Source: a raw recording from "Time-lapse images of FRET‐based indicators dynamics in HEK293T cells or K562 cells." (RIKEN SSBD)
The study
Clustered protocadherins are cell-surface adhesion proteins involved in neuronal self-recognition. Two separately transfected populations of live human HEK293T cells were mixed and imaged 24 h later (Olympus FV1000 confocal, 60x, one plane). Here one population expresses mouse γB2 with the donor mTurquoise2 in extracellular domain EC1; the other expresses a chimera (γB2 with EC2-EC3 from γA3) with the acceptor Venus in EC5. Both lack the intracellular domain and have optimized linkers. Both panels show the same 27.6 x 7.2 µm field: top, cyan, donor (405 nm excitation); bottom, yellow, acceptor excited directly at 515 nm, so not a FRET channel. 60 frames, about 1.03 s apart, 0 to 61.0 s; 0.046 µm per pixel. Between frame 10 (9.3 s) and frame 11 (10.4 s) a brief full-power 515 nm pulse was aimed at an undrawn 2.8 µm circle, about 32% from the left and 37% from the top of each panel. Lightly smoothed, enlarged 3x; fixed contrast per channel; no drift or fading correction; brightest donor pixels saturate.

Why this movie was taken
It is one of a set of single-contact recordings comparing matched with mismatched protocadherin pairs, and original with optimized linkers. This is a mismatched pair. Donor brightening in the bleached spot would indicate FRET there.

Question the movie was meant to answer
Does donor signal in the targeted spot change after the pulse, compared with the rest of the contact?

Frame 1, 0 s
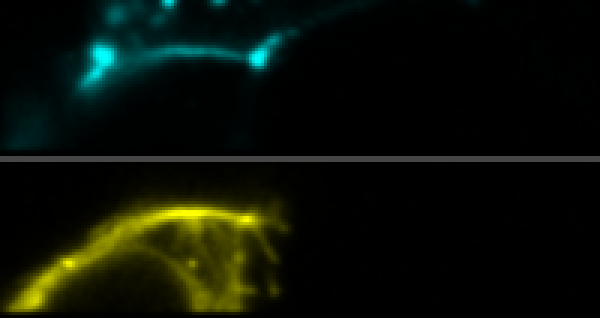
Two HEK293T cells press against each other, each displaying a different protocadherin: γB2 with mTurquoise2 in EC1 on the donor cell (upper side), and the γA3-EC2-EC3 chimera with Venus in EC5 on the acceptor cell (lower side). From other work, matched clustered protocadherins bind in trans as antiparallel dimers, EC1 to EC4 and EC2 to EC3, which would bring EC1 of one near EC5 of the other. Mismatched EC2-EC3 should disfavour that pairing. Bleaching Venus at the middle of the contact will test this: donors losing FRET to it should brighten there.

Before the pulse, the two proteins run along the same curved border. The donor forms a thin line between two bright accumulations and is much fainter on the membrane leading away from the contact; Venus is brightest at the crest of the curve. This could reflect some trans engagement, but membrane folds, cis clustering or membrane orientation could also produce it, and colocalization at this resolution does not show binding. Donor puncta inside the upper cell are probably protein in secretory or endocytic vesicles. In the lower cell, Venus also marks an internal network and an arc around a dark region, probably ER and nuclear envelope, and fine protrusions beyond the contact's end.

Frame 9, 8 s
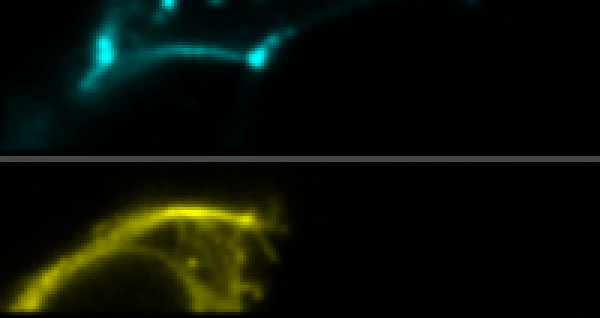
The contact holds steady before the pulse: donor γB2 and the Venus chimera keep the same curved border, with no sign that either protein is building up or leaving the middle of the junction. That gives the bleach test a usable baseline where it matters.

The membrane around it is livelier. At the contact's far end, next to the upper cell's vesicles, the donor accumulation stays rounded for about 4 s, then stretches into a narrow column reaching into the donor cell while its tail along the border weakens. Within seconds, this is more likely a membrane fold or ruffle tilting, or a vesicle passing alongside, than new protein delivery or binding; saturation hides any change in amount. Being outside the targeted spot, this accumulation makes a poor reference.

In the acceptor cell, a Venus punctum on the flank is gone by 1 s, probably having left the plane, and fine protrusions shift. Venus also dims modestly across the cell, probably from imaging bleaching, so later losses must be judged against that drift.

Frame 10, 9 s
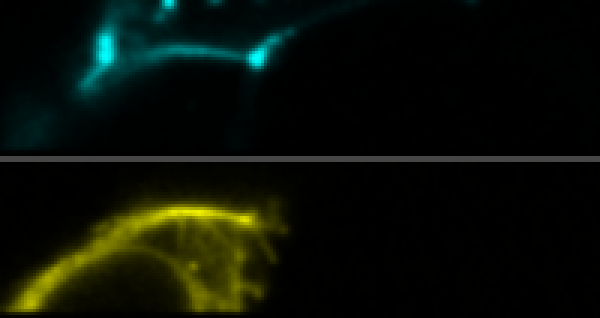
The contact is essentially unchanged in this last frame before the pulse: donor γB2 and the Venus chimera still follow the same border, and neither is visibly gathering at or leaving the crest, where the bleach will land. Small brightness differences along the donor line are no larger than frame-to-frame flicker, so the donor baseline there looks flat. The donor accumulation at the vesicle-side end also keeps its column shape, so its earlier stretching has paused.

In the acceptor cell, the Venus crest is marginally dimmer, in line with the slow imaging bleaching already noted. A small intracellular punctum beside the probable nuclear envelope shifts by a fraction of a micrometre and fades slightly, perhaps a vesicle jostling or moving out of focus.

This steadiness says nothing about binding: an engaged pair and two unbound proteins on apposed membranes could both look like this.

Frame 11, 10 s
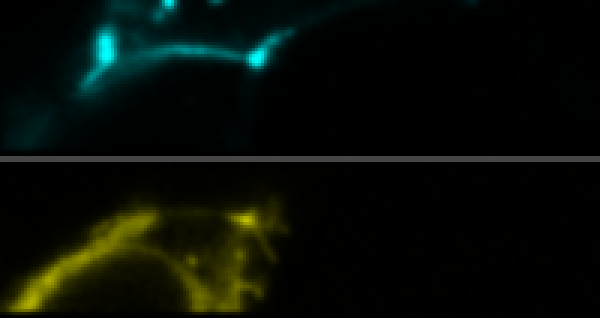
The pulse has destroyed about 88% of the Venus fluorescence on the acceptor cell's stretch of the contact. The crest, brightest a second ago, is now barely visible, while the chimera still glows on the flank and at the contact's end, although these lose nearly a fifth close to the target and only about 5% farther away, so bleaching spreads somewhat past the circle. The proteins themselves have probably stayed in place with their chromophores bleached, since the apposed donor line remains continuous. The internal network beneath the crest, probably ER, also loses about three quarters, as expected for light passing through the cell. The gap's clear borders show that unbleached surface chimera has not substantially refilled it by this frame.

Donor γB2 opposite the gap is only 3-4% brighter than a second ago, just above its earlier 1-2% flicker, and the less bleached line near the junction rises at least as much, so this is not a local response. In matched γB2 contacts recorded the same way, the targeted donor jumps by more than 40% at once. Strong FRET here therefore looks unlikely, consistent with mismatched EC2-EC3 failing to pair. One frame cannot exclude a small gain, and weak FRET could also reflect unfavourable fluorophore distance or orientation, or too few engaged donors.

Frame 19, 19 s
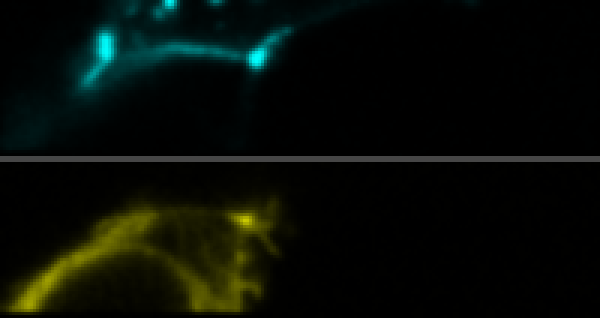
Unbleached Venus chimera is starting to move back into the bleached zone, more inside the cell than along the contact. Over 9 s the network beneath the crest, probably ER, climbs from about 30% to 45% of its level before the pulse, allowing for imaging fading, while the crest line rises only from about 12% to 16%. The neighbouring flank dims by about 16%, against 4% farther away, and its sharp boundary with the gap softens. Gradual filling beside a fading edge suggests diffusion, probably mainly through the ER. At least some chimera is therefore mobile, but because blur from the network reaches the crest, little of its small gain can be credited to surface protein.

Donor γB2 opposite the gap still shows no brightening beyond flicker, averaging within about 1% of its level before the pulse, and the rest of the line is similar. This strengthens the earlier reading that FRET here is weak or absent: Venus remained depleted throughout these frames, so a large donor gain should have appeared.

The acceptor cell's small punctum drifts slightly and is gone by 16 s, probably a vesicle leaving focus.

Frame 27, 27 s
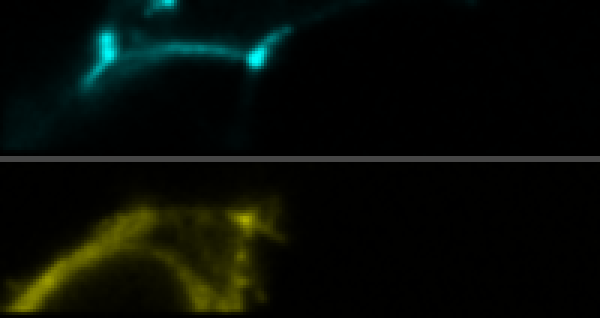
The acceptor cell's Venus-depleted zone persists along the contact while its interior keeps refilling slowly. Over 8 s the crest and the network beneath it gain little visible signal, but fluorescence far from the pulse falls by about 11% in the same time, so incoming chimera is being partly hidden by imaging bleaching. Allowing for that, the network, probably ER, reaches about 55% of its level before the pulse, and the crest only about 20%. Surface chimera therefore exchanges slowly, but this is not evidence of trans binding, since crowding or a small mobile surface pool would look similar.

Donor γB2 opposite the gap still keeps its brightness within flicker, with no gain over the rest of the line. With acceptor still scarce, this again argues against strong FRET for this mismatched pair, though not against a small change.

Elsewhere, the donor column's brightest part settles toward its base, probably a fold shifting. Several vesicle-like puncta leave view, and the acceptor cell's fine protrusions swing and shorten, so both cells remain active around a steady contact.

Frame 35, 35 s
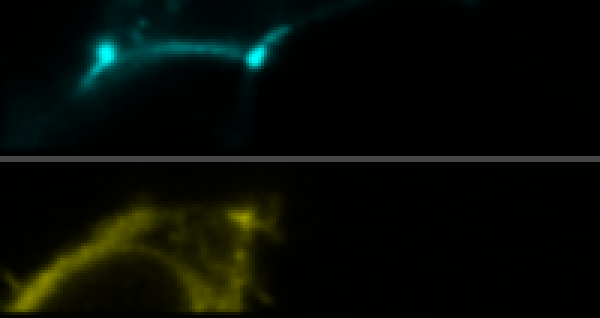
The donor cell's membrane fold at the vesicle-side end of the contact collapses back: its column keeps its height until about 31 s, then shortens and is a compact, rounded spot on the border by 34 s. This undoes the stretching seen before the pulse, and such reversibility favours a fold or ruffle tilting, or a vesicle docked alongside, over lasting protein build-up. Saturation still hides the amount. Nearby, the large donor punctum fades out of view and small ones shift about, probably vesicles moving through the plane.

Donor γB2 opposite the bleached crest shows no gain, slipping by a few percent after 33 s, so the case against strong FRET holds.

In the acceptor cell, a faint Venus patch just under the crest creeps toward the junction and merges with it by about 33 s; the crest then loses roughly a quarter of its weak signal, so part of its apparent refilling was this moving material rather than chimera settled at the contact. The interior meanwhile keeps brightening, and a faint mesh shows in it, suggesting that most returning chimera lies in ER. A fine protrusion extends from the lower flank.

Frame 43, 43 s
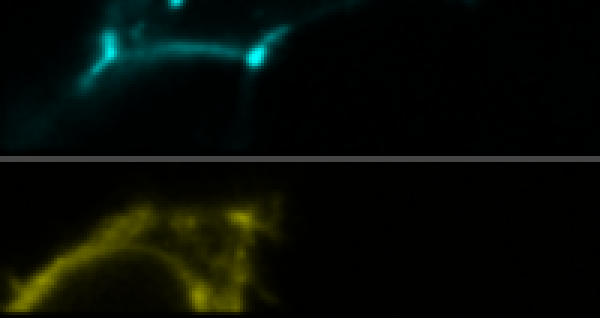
Vesicles in the acceptor cell carry Venus chimera through the plane. By 38 s one brightens beside the probable nuclear envelope, stays nearly still, then fades. A second moves from the outer flank toward the contact, reaching about 0.7 µm/s by 40 s, consistent with motor-driven transport, then disappears. By 41 s a Venus patch that was faintly present just beneath the bleached crest brightens, but it lies nearly 2 µm from where the vesicle was last seen, so the two are not clearly the same, and fusion with the membrane isn't shown.

The moving vesicle also gives faint signal in the donor channel. Its bright neighbour does too, but about seven times less for its Venus, as does little more than a trace from the probable vesicle seen before the pulse. Venus bleed-through or autofluorescence could explain the weak ones, but bleed-through alone would not explain the moving one. Uptake of donor γB2 from the other cell or an autofluorescent lysosome are guesses.

Donor γB2 opposite the bleached crest still shows no gain. The vesicle-side fold rises into a column again, supporting reversible membrane movement, and a bright donor punctum enters the upper cell's plane.

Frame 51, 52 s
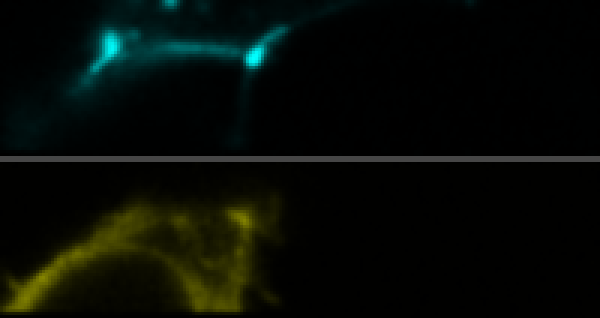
The acceptor cell's bleached contact still fails to refill, although its interior does. The crest stays at roughly a fifth of its Venus level before the pulse after allowing for imaging fading, while the network beneath it, probably ER, has regained about three quarters. The chimera in the interior is thus mobile, and exchange at the contact surface is much slower. The patch beneath the crest loses the side lobe it had at 43 s but otherwise keeps its place and brightness without spreading along the contact, so delivery to the membrane remains unsupported. The punctum beside the probable nuclear envelope is gone by 47 s, and strands of the interior mesh shift, as expected of a moving ER.

Donor γB2 opposite the crest shows no gain; it has drifted about 7% below its level before the pulse, in line with slow fading. The line flattens slightly.

The donor cell's vesicle-side fold broadens from about 44 s and leans toward the contact with little loss of height, another reversible shape change. A faint donor strand along the acceptor cell's outer side, below the far accumulation, has been there since the start and has strengthened gradually to nearly twice its first signal. It is probably a thin donor-cell process or membrane sheet tilting into the plane; its slow rise outside the bleached spot isn't the expected FRET response.

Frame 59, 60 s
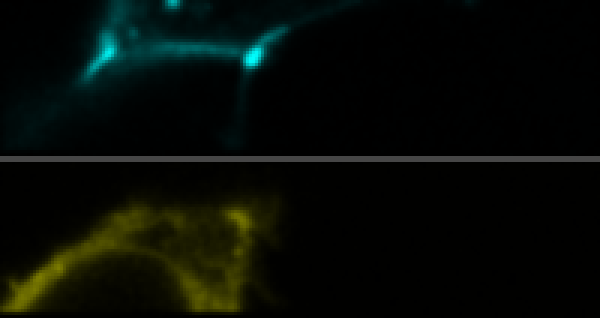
The contact ends the recording with donor γB2 opposite the bleached crest still following the same line, now about 9% dimmer than before the pulse, with no local gain. The movie therefore shows no donor response to losing acceptor. Matched γB2 contacts recorded the same way brighten by more than 40% and hold that gain, so the assay does detect binding; its absence here fits mismatched EC2-EC3 preventing the trans pairing that would bring the fluorophores together. Weak FRET, or binding in another geometry, remains possible.

The acceptor cell's crest gains no clear Venus, while the network beneath it, probably ER, approaches its level before the pulse once imaging fading is allowed for. Vesicles keep moving: one punctum appears beneath the crest at 55 s and leaves view by 59 s, while another creeps about half a micrometre along the flank, away from the contact.

In the donor cell, the vesicle-side fold shrinks and leans and its border tail shortens, while diffuse signal extends up into the cell from about 57 s, probably membrane tilting into the plane. The faint outer strand persists, favouring a stable process or sheet.

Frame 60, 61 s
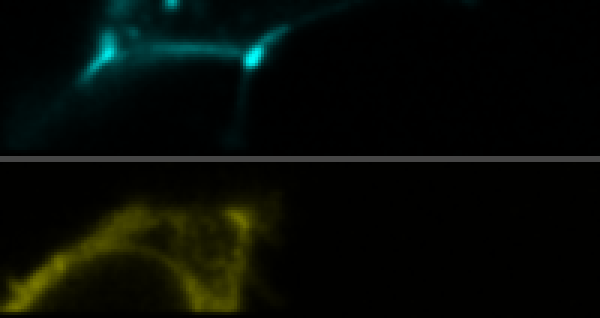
The system is essentially unchanged in this last second. Donor γB2 opposite the bleached crest holds the same line. The line looks slightly crisper, but its bleached part does not gain over the rest, so this is probably flicker or a small focus shift rather than delayed donor dequenching. The answer therefore stands: there is no visible donor response to acceptor loss, with weak FRET not excluded.

In the acceptor cell, the crest is still depleted of Venus chimera. The strands around a dark gap in the interior mesh shift slightly, probably ER remodelling within a second, although signal this faint makes fine detail uncertain. The punctum on the flank stays almost in place, so its earlier creep has paused. In the donor cell, the vesicle-side fold, the diffuse signal above it and the faint outer strand all persist.

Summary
Two HEK293T cells share a contact, with donor-tagged γB2 on one and the Venus chimera on the other. Matched protocadherins pair antiparallel across contacts in other work (PMC5106212), which would bring these fluorophores close; mismatched EC2-EC3 should disfavour this. From 0 to 9 s both proteins followed one border, a steady baseline apart from modest Venus fading. By 10.4 s the pulse had removed about 88% of Venus from the crest and three quarters from the probable ER beneath it, while donor γB2 opposite showed no local gain. Chimera then returned mainly inside the cell: allowing for imaging fading, the network rose from about 30% of its earlier level to about 90% by 60 s, but the crest only from about 12% to 22%. Meanwhile, a donor-cell fold at the vesicle-side end changed height and width repeatedly, acceptor-cell vesicles passed through the plane, and a faint donor strand beside the acceptor cell, present from the start, gradually doubled in signal. The contact line flattened slightly, but the cells stayed joined to 61 s.

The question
No donor change specific to the targeted spot follows the pulse. Over the first ten frames after it, the donor line there averages within about 1% of its earlier level, with frame-to-frame flicker of 1-2%. A brief rise at 10.4 s, about 5% above the average before the pulse, also appears on the less bleached line beside the spot and does not last. Later the line slowly dims by about 9%. The same measurement on other recordings of this set finds sustained gains of about 45% in two matched γB2 contacts and 24% in a matched chimera contact, but none in two other mismatched contacts. The assay therefore detects binding, the chimera can take part in it, and this mismatched contact lacks a comparable response. That is good support for EC2-EC3 mismatch preventing the FRET-producing trans pair. A gain of a few percent is not excluded, and absence of FRET is not absence of binding, since another geometry or few engaged donors could hide it. Few contacts were compared, and expression levels differ between them.

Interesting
1. The interior refills but the contact does not, although the protein lacks its intracellular domain. ER chimera is probably mobile while surface chimera is slow or its supply limited. Matched contacts and another mismatched one also barely refill, so this is not a sign of matched trans binding; crowding or cis assembly are guesses. Confidence is moderate for the contrast, low for its cause. Compare recovery at contact and free membrane using sparse imaging and a surface-only label.

2. One acceptor-cell vesicle, moving toward the contact until 40 s at up to about 0.7 µm/s, carried Venus and donor-channel signal. Other Venus puncta give a much weaker donor signal, about seven times less for its Venus in one neighbour, so bleed-through alone is unlikely. It might contain γB2 taken up from the other cell, or be an autofluorescent lysosome. The movement is clear, uptake a guess. Image Venus-only cells and mixed cultures with lysosome markers, then block endocytosis.

3. Donor γB2 is concentrated at both contact ends, but Venus has a matching bright spot only at the end away from the vesicles. The vesicle-side accumulation is therefore probably a fold of the donor cell alone, while the other end may be a shared membrane junction, from which the donor strand runs on beside the acceptor cell. Confidence is moderate for the fold, low for the junction. Membrane dyes, unsaturated z-stacks and actin inhibition would test this.

